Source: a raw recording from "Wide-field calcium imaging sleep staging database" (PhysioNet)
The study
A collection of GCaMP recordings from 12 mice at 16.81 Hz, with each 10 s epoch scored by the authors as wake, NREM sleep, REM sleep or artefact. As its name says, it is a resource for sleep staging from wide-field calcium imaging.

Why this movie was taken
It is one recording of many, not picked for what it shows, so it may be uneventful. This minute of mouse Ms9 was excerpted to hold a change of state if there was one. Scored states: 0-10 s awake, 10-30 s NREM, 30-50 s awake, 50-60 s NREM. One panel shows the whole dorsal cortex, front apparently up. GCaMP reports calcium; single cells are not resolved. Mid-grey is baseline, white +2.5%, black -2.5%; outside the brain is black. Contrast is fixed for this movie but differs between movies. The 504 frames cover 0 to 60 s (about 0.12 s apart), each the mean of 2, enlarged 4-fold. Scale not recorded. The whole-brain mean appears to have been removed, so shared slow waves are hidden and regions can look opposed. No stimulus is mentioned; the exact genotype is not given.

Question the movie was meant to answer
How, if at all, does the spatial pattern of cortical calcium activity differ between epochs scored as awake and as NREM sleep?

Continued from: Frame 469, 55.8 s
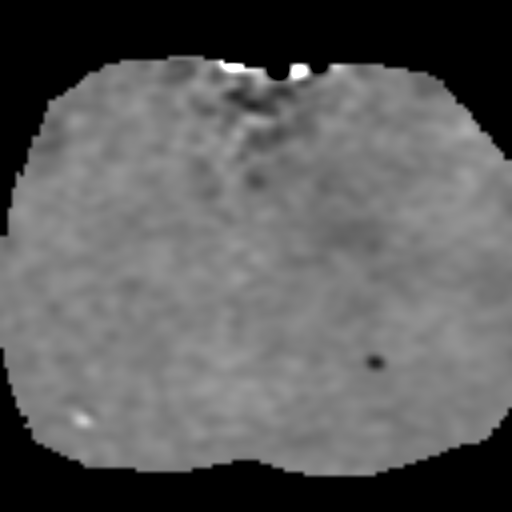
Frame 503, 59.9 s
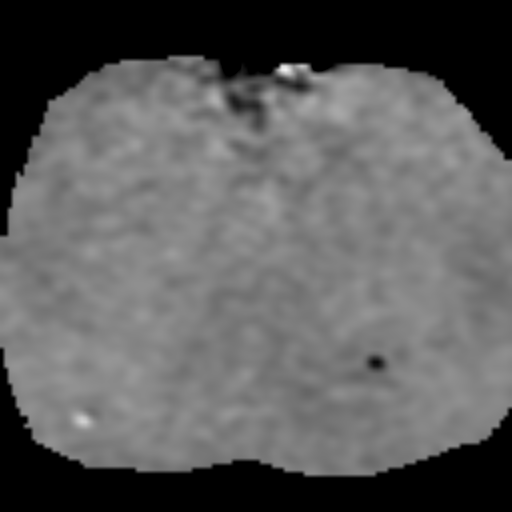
Local dips return to the cortex late in this NREM epoch, which weakly supports light sleep with partly local slow waves. Frontal cortex is faintly dark on both sides at 56.5 s, with medial sensorimotor cortex brighter. The dip deepens opposite the bright dot to about -0.6% at 57.3 s, with little change across the midline, and fades by 58.1 s. A second, smaller dip on both sides follows at 58.8-58.9 s while posterior cortex is brighter, and by 59.5 s frontal cortex has risen about 0.3% above the brain mean on both sides, with medial cortex opposite the dot slightly dark. Only weak differences remain at 59.9 s.

Frontal neurons probably quietened briefly and then recovered, but at about half the amplitude seen near 18-24 s, and no movement of the dip from area to area is clear.

Across the minute, rapid frontal swings are about three times larger at 16-26 s than in scored wake, but they fade before the NREM label ends and barely exceed wake levels here. Scored wake is marked instead by brief dark-vein events with brighter sensorimotor cortex and by slower sensorimotor rises. Neither feature separates the states alone, and mean removal hides any shared slow waves.

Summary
Cortical neurons, driven by thalamus and arousal systems, tend to fire steadily in wake; in NREM, other work shows populations alternating between firing and silence. GCaMP reports pooled calcium, here as each region's departure from the brain mean. The awake cortex was mostly even at first, broken at 5.6 s by a 0.3 s event in which the sagittal sinus darkened and somatosensory cortex brightened on both sides, probably a shared calcium rise. Frontal cortex then rose repeatedly at 8.6-14.0 s. From 16 to 26 s it swung rapidly, with its deepest fall against posterior cortex at 18.6 s, probably from local silent phases. These swings faded by 26 s and left a one-sided frontal offset lasting past scored waking to 32.6 s. A burst at 33.0-33.3 s began a 4.6 s rise of somatosensory cortex, with an edge strip at 36.3-37.0 s suggesting movement. Sensorimotor cortex rose again at 39.2-41.4 s, ending with another dark-vein event at 41.3 s. The cortex was then fairly even; the second NREM epoch held one front-back swing at 52.3 s and weak dips at 57.3 and 58.8 s.

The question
The movie answers partly. Rapid frontal fluctuations (0.7-3.5 Hz) were about three times larger at 16-26 s, within NREM, than in scored wake, with dips often 0.6-1 s apart and posterior cortex moving oppositely. Wake instead held brief dark-vein events (5.6, 33.2, 37.5 and 41.3 s) and sensorimotor rises lasting seconds. Neither feature separates the states alone: fast swings were weak at 26-30 s and only slightly above wake in the second NREM epoch. In other recordings of this mouse they were larger in NREM in one but not another, and sharp darkening where the venous sinuses meet, though commoner in wake, also occurred in NREM. One mouse's minute, 10 s scores and removal of shared slow waves prevent a firm conclusion; the difference may lie more in tempo and synchrony than in a fixed pattern.

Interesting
1. Frontal cortex swings rapidly during part of NREM and stops about four seconds before the label changes. This may mark a stretch of local slow waves before sleep lightens. Confidence is good for the swings, low for their meaning. Their direction varies: mid-level cortex dimmed first at 18.1-18.5 s, frontal cortex first at 21.5-21.9 s. The twofold larger swings opposite the bright dot recur in this mouse's other recordings in both states, so uneven optics or labelling is likely. Test with electrodes in both hemispheres and unsubtracted calcium.

2. Somatosensory cortex stays raised on both sides at 33.0-37.6 s after the vein event, then falls together with probable movement ending. Waking movement may set this pattern. Confidence is good for the rise, moderate for movement. Test with video, EMG and pupil recordings.

3. The sagittal sinus and its posterior meeting point darken within about 0.1-0.2 s at 5.6, 33.2, 37.5 and 41.3 s. They may mark shared calcium rises that the veins do not follow, or motion. In other mice running first lowers blood in the midline draining veins (PMC11931294), arguing against extra venous blood. Confidence is good that vessels are involved, low on cause. Test with the unsubtracted mean, reflectance imaging of haemoglobin, a calcium-insensitive fluorophore and motion tracking.

